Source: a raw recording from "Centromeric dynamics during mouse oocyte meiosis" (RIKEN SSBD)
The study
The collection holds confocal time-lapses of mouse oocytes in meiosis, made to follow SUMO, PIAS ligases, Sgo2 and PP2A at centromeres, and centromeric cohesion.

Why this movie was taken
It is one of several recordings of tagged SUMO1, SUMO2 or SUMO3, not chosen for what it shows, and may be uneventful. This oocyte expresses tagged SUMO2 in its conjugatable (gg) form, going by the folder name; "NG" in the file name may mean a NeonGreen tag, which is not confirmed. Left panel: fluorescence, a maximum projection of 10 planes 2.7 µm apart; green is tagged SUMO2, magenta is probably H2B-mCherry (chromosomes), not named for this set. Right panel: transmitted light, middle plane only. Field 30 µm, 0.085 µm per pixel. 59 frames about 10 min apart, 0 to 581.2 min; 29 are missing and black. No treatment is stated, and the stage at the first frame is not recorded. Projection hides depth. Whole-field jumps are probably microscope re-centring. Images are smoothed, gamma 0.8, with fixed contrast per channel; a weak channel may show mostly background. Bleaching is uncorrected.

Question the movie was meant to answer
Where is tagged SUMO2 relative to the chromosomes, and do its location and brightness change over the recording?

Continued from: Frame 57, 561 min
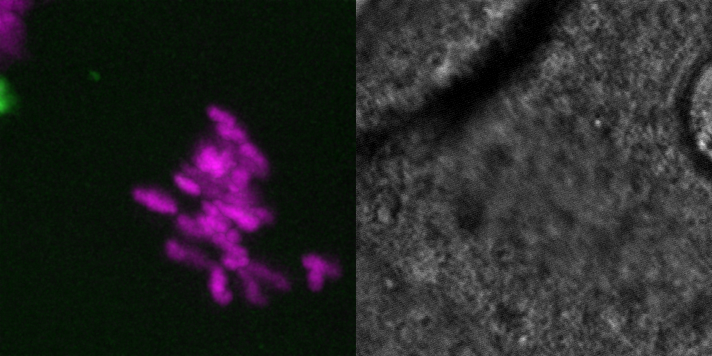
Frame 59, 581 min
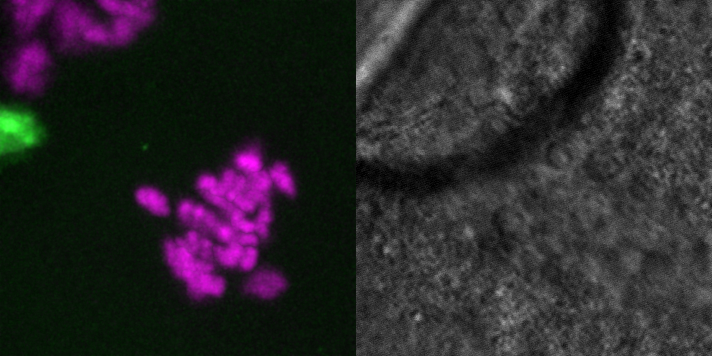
The oocyte is gathering its meiosis II chromosomes more closely but remains in prometaphase II when recording ends. Their spread falls from about 18 by 17 µm to 14 by 13.5 µm, with most narrowing by 571 min. Several rods again point roughly the same way, while three bodies still sit at the margin and no plate has formed. Spindle motors and growing kinetochore attachments probably draw them together, although rotation could contribute. Sister chromatids probably remain joined, but the projection does not resolve their centromeres.

More of the polar-body chromatin comes into view as the field shifts, showing distinct clumps rather than a smooth nucleus and further supporting extrusion. It carries no detectable SUMO2. The bright patch beside it lies in the presumed polar body near its boundary with the oocyte. That position suits a midbody remnant, which in other mouse oocytes forms by metaphase II (PMC10654508), but an aggregate or autofluorescence remains possible.

The last distinct SUMO2 foci have gone from the oocyte's chromosomes, leaving only a faint trace, while diffuse SUMO2 in the cytoplasm is the highest of the recording. Loss from chromatin therefore does not reflect a shortage of tagged protein or general bleaching; removal by SUMO proteases as meiosis II begins is a likely cause.

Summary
In meiosis I, a mouse oocyte must attach 20 bivalents to a spindle without centrosomes, then separate homologues while keeping sister chromatids joined. This oocyte began in probable early prometaphase I, with tangled chromosomes around an empty centre, and compacted them into distinct bivalents by 40–60 min. For about three hours more it shuffled them over roughly 20–25 µm, forming bands that soon dissolved, probably through unstable kinetochore attachments. From 271 min many bivalents shared one orientation, suggesting a bipolar spindle axis, and they packed together by 351 min. Stretched rods at 421 min and a plate-like band about 10 µm wide at 431 min preceded anaphase I, with two sets about 17 µm apart by 451 min. Separase presumably cut arm cohesin. A compact ring and furrow-like boundary followed at 471 min. By 551–561 min separate rods indicated meiosis II, with chromatin beyond the boundary supporting polar body extrusion. The oocyte ended in prometaphase II without a plate.

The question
Tagged SUMO2 comes and goes on the chromosomes. It coated chromatin at 0–10 min, with a brighter focus at the ring's inner edge, and had mostly left by 40–60 min; the focus was gone by 50 min and one flank bivalent kept a faint patch longest. From 120 to about 310 min SUMO2 on chromosomes was at or below detection. A trace returned by 351–381 min and was clear at 421–431 min, dimming at anaphase (451 min). The compact telophase set then gained it strongly: excess over cytoplasm rose about fivefold by 471 min and peaked at 491 min, far more than H2B. By 531 min it had halved and broken into foci about 1 µm wide, and only a trace remained at 581 min. H2B was equally bright when SUMO2 was absent, so bleed-through cannot explain this. Diffuse SUMO2 in the cytoplasm rose throughout the last two hours, probably from continued expression. No centromere marker shows whether the foci are centromeric, and signal cannot separate conjugated from free SUMO2.

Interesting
1. SUMO2 peaks on chromatin between the two divisions and leaves as meiosis II begins. Two sister SUMO2 oocytes that divided show a similar rise and fall. In somatic cells SUMO-2 modifies RepoMan on telophase chromosomes to help rebuild the nuclear lamina (PMC8445599). The oocyte skips a full interphase, so rapid removal might help prevent nuclear reassembly. Confidence in the wave is high, in this role low. A non-conjugatable SUMO2, or blocking SUMO conjugation or proteases at anaphase, would test it.

2. The late foci suggest that SUMO2 persists at discrete sites after leaving the arms. Pericentromeric chromatin, where Sgo2–PP2A protects cohesin, is a candidate. Confidence is low to moderate. Co-imaging a centromere marker and Sgo2 in 3D would test it.

3. Bivalents shared an orientation from 271 min, long before the tighter band at 431 min. Biorientation may precede stable positioning. Confidence is moderate, because the spindle is unlabelled and depth hidden. Tracking labelled kinetochores and microtubules in 3D would test it.

4. A bright SUMO2-channel body appears in the presumed polar body from 511 min, near its boundary with the oocyte by 581 min. Similar bodies appear in three sister oocytes that divided, two with SUMO2 and one with SUMO1, so chance debris is unlikely. A midbody remnant is possible, but so are an aggregate or autofluorescence. Confidence that it recurs is high, in its identity low. Uninjected controls, SUMO immunostaining and a midbody marker such as MKLP1 would separate these.

